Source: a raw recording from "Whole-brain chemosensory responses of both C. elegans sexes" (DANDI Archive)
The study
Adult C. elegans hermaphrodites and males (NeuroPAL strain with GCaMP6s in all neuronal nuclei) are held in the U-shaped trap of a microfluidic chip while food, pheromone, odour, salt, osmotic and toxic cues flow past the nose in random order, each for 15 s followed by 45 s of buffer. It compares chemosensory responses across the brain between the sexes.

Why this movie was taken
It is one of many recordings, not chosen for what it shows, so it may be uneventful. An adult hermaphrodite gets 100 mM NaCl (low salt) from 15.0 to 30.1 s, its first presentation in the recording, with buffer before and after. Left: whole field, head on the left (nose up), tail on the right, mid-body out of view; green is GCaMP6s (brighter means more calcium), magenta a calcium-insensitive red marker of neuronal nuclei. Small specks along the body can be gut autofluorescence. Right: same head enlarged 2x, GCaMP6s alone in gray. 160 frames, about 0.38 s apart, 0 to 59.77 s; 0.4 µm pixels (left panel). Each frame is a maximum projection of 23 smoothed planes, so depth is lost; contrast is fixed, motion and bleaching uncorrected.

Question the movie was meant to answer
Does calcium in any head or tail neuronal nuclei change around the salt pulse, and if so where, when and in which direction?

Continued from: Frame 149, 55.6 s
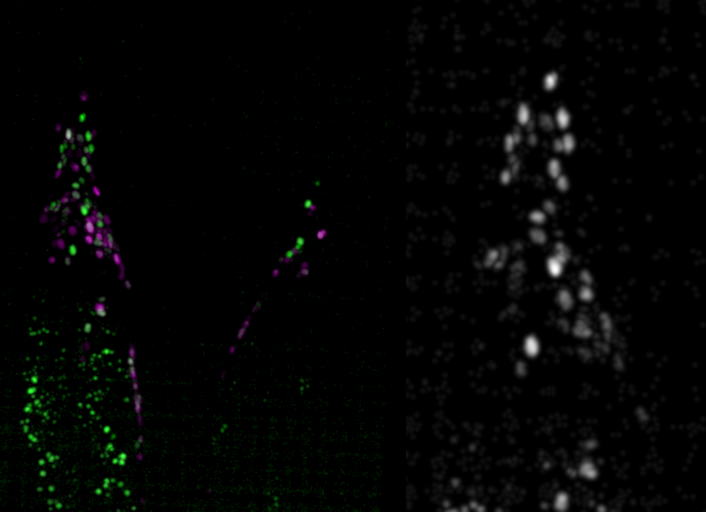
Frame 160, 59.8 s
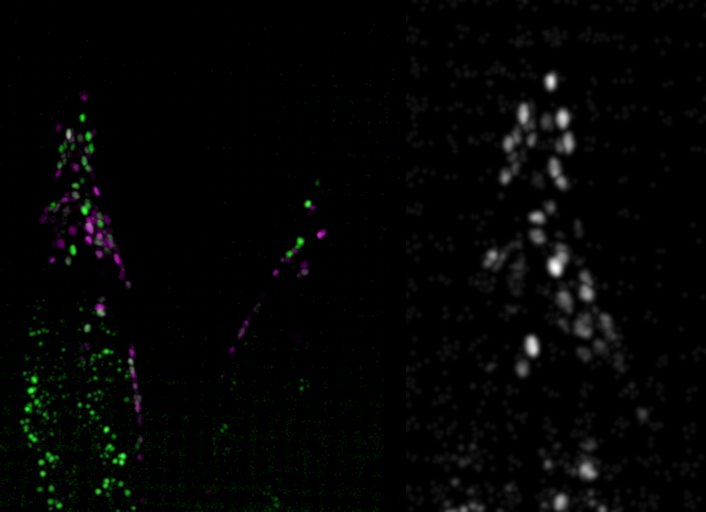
The nervous system ends the recording near its buffer baseline, and the large head nucleus that brightened during salt stays dark in GCaMP6s almost 30 s after the valve closed. The dim ventral nucleus stays near its recovered level. The other dim nuclei vary only within flicker, and the bright head and tail nuclei end somewhat below where they began, a slow loss that bleaching would explain.

Across the minute, the clearest GCaMP6s changes are one rise, in the large nucleus just in front of the bright rear one, starting about 3 s into salt and gone about 5 s after it, and one fall to less than half with slow recovery, in a dim ventral nucleus. An ON cell such as ASEL and an OFF cell such as ASER would show these directions. But the calcium-insensitive marker changed the same way in both nuclei, and in a few others with little GCaMP6s change, so the movie ties these nuclei to the salt pulse without proving that their calcium changed. No clear tail or network-wide response appeared.

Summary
C. elegans amphid sensory neurons sample fluid at the nose and signal through the nerve ring to interneurons and motor neurons; nuclear GCaMP6s follows their calcium with some delay. In buffer (0–15 s) most head and tail nuclei stayed at baseline. Salt came on at 15.0 s. From about 17.7 s one large posterior head nucleus, just in front of the bright rear one, gained GCaMP6s. It reached a plateau by about 22.5 s and held it, with a shallow dip near 27–28 s, until salt ended at 30.1 s, then was near background by 35 s and stayed there. A dim ventral nucleus did the opposite: its GCaMP6s fell from about 16–17 s to about 45% of its onset level by 30 s and recovered over the next 15–25 s. No network-wide switch appeared.

The calcium-insensitive marker changed with them. In the large nucleus it rose at least fivefold at the rim, with the same climb, dip and fall, and drifted by about a third even before salt; in the ventral nucleus it fell and recovered too.

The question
Partly answered. Where and when: signal changed around the pulse in a few mid and posterior head nuclei, starting about 1–3 s after the valve opened and reversing after it closed. Direction: GCaMP6s rose in one and fell in another. Whether calcium changed is not settled, because the marker did the same. The comparison of 17.7, 27.1 and 36.1 s shows it: rim marker is about 1.6, 5 and 1.6 times its pre-pulse level while GCaMP6s is faint, high and near background. The bright head nuclei and the tail nuclei showed no clear salt-locked GCaMP6s change. Their slow losses by the end fit bleaching. ON and OFF directions fit ASEL and ASER, but no nucleus is identified, and one pulse cannot exclude coincidence.

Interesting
1. The marker should not follow calcium, yet it rose or fell with salt in a handful of nuclei while most stayed level. A depth shift is the ordinary explanation, but the head moved sideways by only about 0.1 µm, and changes of opposite sign lie side by side. The other guess is that the channel presented as the marker carries activity, by optical crosstalk or a channel mix-up. Neither is established; recordings from four other worms did not decide it, since their heads generally moved more. Check the raw volumes plane by plane and the channel order.

2. One nucleus brightened and one dimmed during salt, then both reversed. If the signals are activity, this resembles the ASE ON/OFF pair. ASEL in patch recordings stays depolarised while NaCl is applied (PMC6401061), which would suit the plateau. Low confidence; identify both with NeuroPAL colours and compare repeated pulses.

3. The large nucleus began to switch off sooner after the valve closed (about 1 s) than it switched on (about 3 s), and a lateral nucleus brightened in the marker only, from about 32.7 s. Unequal fluid exchange could explain the first, and an OFF cell or tissue movement the second. Low confidence; add a dye that reports salt at the nose.

